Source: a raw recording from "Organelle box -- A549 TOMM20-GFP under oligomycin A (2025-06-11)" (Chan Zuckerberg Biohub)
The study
Live, uninfected A549 human lung adenocarcinoma cells, GFP-tagged at the endogenous TOMM20 (mitochondrial outer membrane), were given oligomycin A (0.5 or 5 µM), which blocks mitochondrial ATP synthase, or the vehicle DMSO. Filming began about 3 h or 21 h after treatment, nine fields per condition, on a spinning-disk confocal.

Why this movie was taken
It is one field of the 0.5 µM, 21 h condition, not chosen for what it shows. Top left: TOMM20-GFP. Top right: brightfield, one plane. Bottom left: nuclear stain. Bottom right: merge, GFP green and nuclear stain magenta. There are only 3 frames, at 21, 22 and 23 h after treatment; 0.349 µm per pixel. Cells can move, divide or detach unseen between frames. GFP is a maximum projection that may not span the cells' whole depth. Fluorescence is reduced in size and shown at fixed contrast with gamma 0.7; the brightest parts can saturate. Bleaching, drift and focus are not corrected. Drug addition is not filmed, and fields of one well may overlap and are not independent replicates.

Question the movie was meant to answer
What do the mitochondria, nuclei and cells look like from 21 to 23 h after 0.5 µM oligomycin A, and does anything change between frames?

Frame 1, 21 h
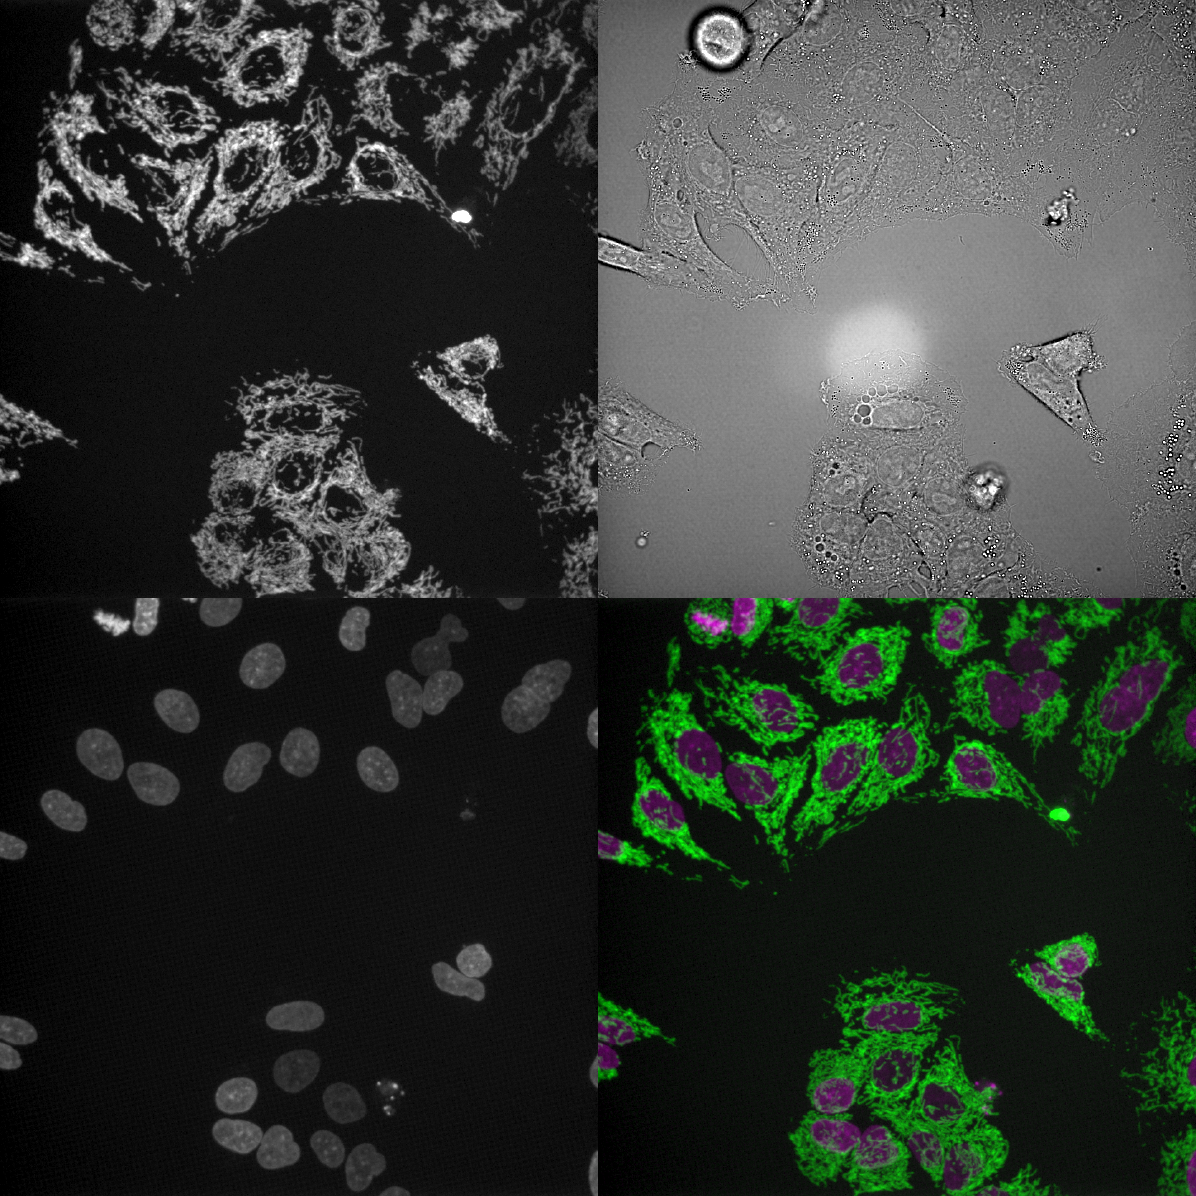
These A549 lung cancer cells carry GFP on endogenous TOMM20, an import receptor of the mitochondrial outer membrane, so the signal reports mitochondrial shape and placement, not membrane potential or ATP. Normally respiration pumps protons across the inner membrane and their return through ATP synthase makes ATP, while fusion, fission and transport along microtubules shape the network. Oligomycin blocks the synthase's proton channel. In human fibroblasts, oligomycin alone cleaved the fusion protein OPA1 by 4 h and partly fragmented the network by 6 h, with ATP then depending on glycolysis (PMC11089353). The test here is how A549 cells look after 21 h of presumed block.

Most cells remain spread and attached, with mainly smooth, oval nuclei; one nucleus is lobed, and one large cell appears to hold two abutting nuclei. Their mitochondria are still largely threads and short tubules, dense around the nucleus and reaching into tapered extensions; threads seen across nuclei probably lie above or below them in the projection. A vehicle-treated field at 21 h shows much the same mix, so no lasting fragmentation by the drug is evident. At the edge of the upper sheet, a rounded cell holds a compact, bright bar of chromatin, consistent with metaphase, so at least one cell has entered mitosis. A granular rounded body beside the lower cluster contains scattered DNA fragments, suggesting apoptosis, and an intensely TOMM20-positive clump is probably a dead-cell remnant. Some lower cells contain large vacuoles; so few cells cannot tie these, the mitosis or the death to oligomycin.

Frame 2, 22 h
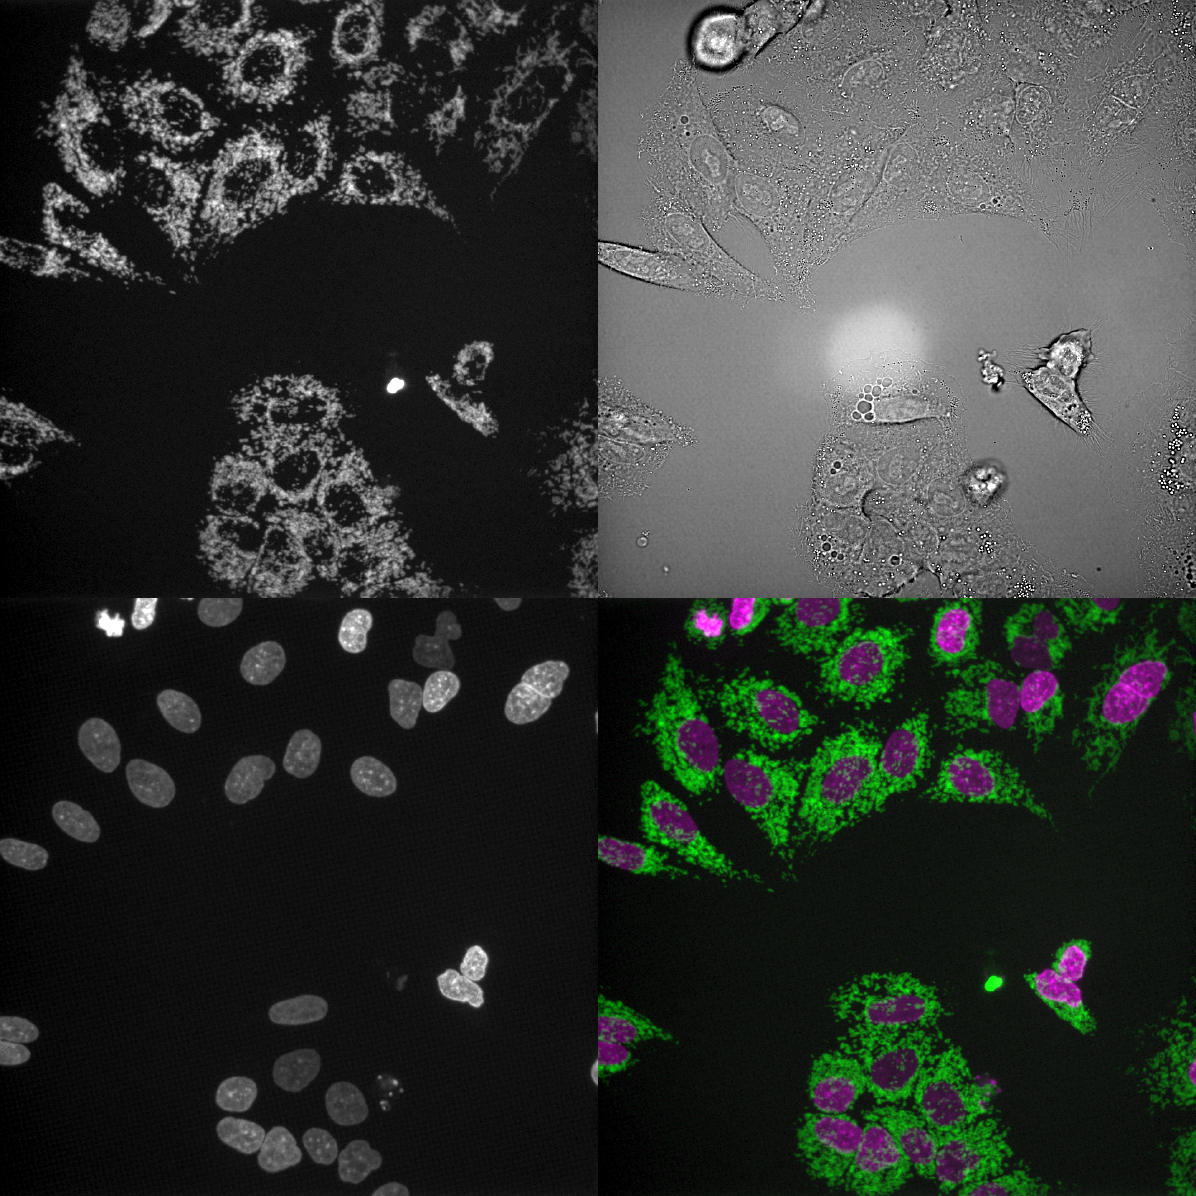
The mitochondrial network has broken up in most cells within this hour: TOMM20 now marks mainly dots and short rods around the same nuclei, although the large cell with two abutting nuclei keeps some threads. Nuclei and brightfield granules remain sharp, so defocus alone is unlikely. Probably DRP1-driven fission now outpaces fusion. Oligomycin is not needed for this: in vehicle-treated fields filmed the same way, mitochondria also shorten over the first hour, apparently less completely, while other oligomycin fields change much as here. A drug present for 21 h would not by itself time the shift to the first hour of filming. Light from the first exposure, perhaps with the DNA dye, is the more likely trigger, with oligomycin possibly adding to it; blue light drives DRP1-dependent fission in retinal cells, though over many hours (PMC6277708).

Most cells stay spread, but the isolated triangular group has contracted, leaving retraction fibres, and the edge beside the large two-nucleus cell has begun to draw in too. The group's nuclei and several in the upper sheet hold two to three times more stain, while others gain little, suggesting uneven dye uptake, export or chromatin compaction. The mitotic cell still has condensed chromatin, now a thicker clump, possibly delayed in mitosis. The TOMM20-bright clump is now in the gap, or a similar one has arrived, supporting loose debris.

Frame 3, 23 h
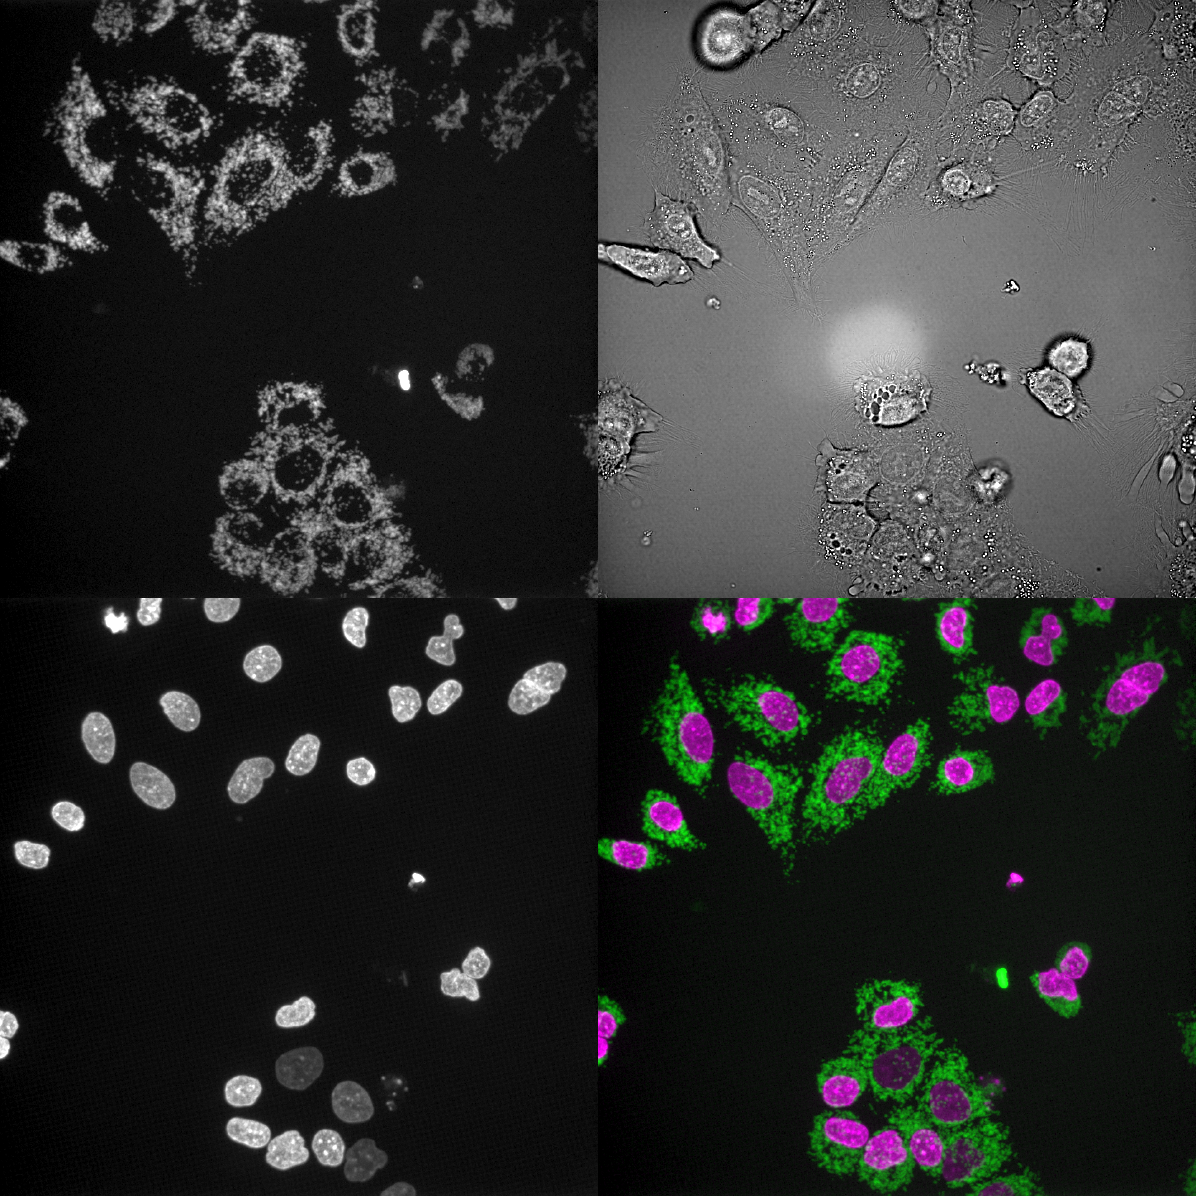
The cells are now losing their spread shape, as the contraction first seen in the triangular group reaches edge cells of the upper sheet, its neighbours around the large two-nucleus cell, the vacuolated cell atop the lower cluster and cells at both side margins. Each has pulled in, several leaving retraction fibres, probably as actomyosin tension overcomes weakening adhesions; parts of the lower cluster also separate along dark seams. Contracted cells' nuclei shrink most, one edge nucleus to about half its area, whereas nuclei in spread cells shrink only modestly. TOMM20 still marks fragments crowded around them, so fission has not reversed. The triangular group's TOMM20 turns dim and hazy, from damage or simply from rounding out of focus.

Nuclear stain rises even in cells that stay spread. Area-summed stain roughly doubles in the typical tracked nucleus, so compaction alone cannot explain it; continued uptake, leakier membranes or failing ATP-driven dye export are possible. A few lower-cluster nuclei stay large and dim, showing uneven responses rather than a brighter lamp. The rounded cell's chromatin remains condensed in the third frame, strengthening the case for mitotic delay. A compact DNA-positive fragment in the gap is probably death debris. Vehicle-treated cells filmed on the same schedule also contract and shrink their nuclei by their third frame, so these changes do not need oligomycin; cumulative light or dye toxicity is the more likely common cause. The large second-hour gain in summed stain is stronger here than in the vehicle or other oligomycin fields examined, so it cannot be assigned to the drug either.

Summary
In A549 cells, mitochondrial shape reflects a balance of fusion, fission and transport, while adhesion and cytoskeletal tension set cell shape. At 21 h, despite presumed ATP synthase block, most cells were spread and TOMM20 marked threads and tubules, much as in a vehicle-treated field. One rounded cell looked metaphase-like, and a body with DNA fragments was probably apoptotic. By 22 h, mitochondria in most cells had become dots and short rods, probably through fission outpacing fusion; the triangular group had contracted and some nuclei held more stain. By 23 h, contraction had reached several edge and isolated cells and part of the upper sheet, leaving retraction fibres; their nuclei shrank, stain rose in most nuclei, and mitochondria stayed fragmented. Many cells inside the sheets remained spread. Fragmentation thus preceded most of the contraction, but order does not prove cause. Vehicle-treated fields go the same way after filming starts, with shortening mitochondria, contracting cells and shrinking nuclei. The shared trigger is therefore probably imaging light, dye or handling; oligomycin is not required, though it may sensitise the network.

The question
The movie answers the descriptive question clearly within this field, and the vehicle fields narrow the cause. Most cells were attached with threadlike mitochondria and mainly smooth nuclei at 21 h, so long exposure to 0.5 µM oligomycin had not broken up the network in most of them. Changes did occur: the 21 and 22 h frames show fragmentation, and the 22 and 23 h frames show wider contraction, nuclear shrinkage and stain gain. Because vehicle cells filmed on the same schedule also change, these events should not be read as the course of drug action. Fragmentation looked milder in the two vehicle fields examined, so a smaller drug contribution remains possible, but a few fields cannot establish it. TOMM20 cannot report ATP, membrane potential or whether the synthase was blocked. Separating light from dye or handling still needs cells left unexposed until the last time point.

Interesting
Mitochondrial fragmentation, stain gain and contraction separate. At 22 h the large cell with two abutting nuclei gained stain while keeping some threads; at 23 h some lower-cluster nuclei stayed dim amid fragments; and in another field of this well mitochondria fragmented while most cells stayed spread and stain rose less. Different processes may control them, perhaps dye export for the stain. I am confident of the separation, not the mechanism. Test with an ABCG2 inhibitor, a membrane-impermeant dye and unexposed fields.

Contraction is strongest at free edges and in isolated cells, so cell–cell contacts may resist tension. Confidence is low to moderate: cells are few, and some sheet cells around the large two-nucleus cell pulled in as well. Compare sparse and confluent cultures, with and without a ROCK inhibitor, which should also show whether contraction needs actomyosin.

The rounded cell has condensed chromatin in all three frames, changing from a bar to an irregular clump. This could be mitotic arrest from low energy, dye or light damage, or death in mitosis; strong blue light is known to prolong mitosis in other human cells (PMC10620154). Yet in another field of this well, a cell with condensed, bar-like chromatin regained an interphase-like nucleus within an hour of filming, so neither oligomycin nor light blocks every mitotic exit. Confidence in delay is moderate, assuming it is the same cell. Test with frequent low-light imaging of a histone marker, cyclin B and a caspase reporter, with DMSO controls.

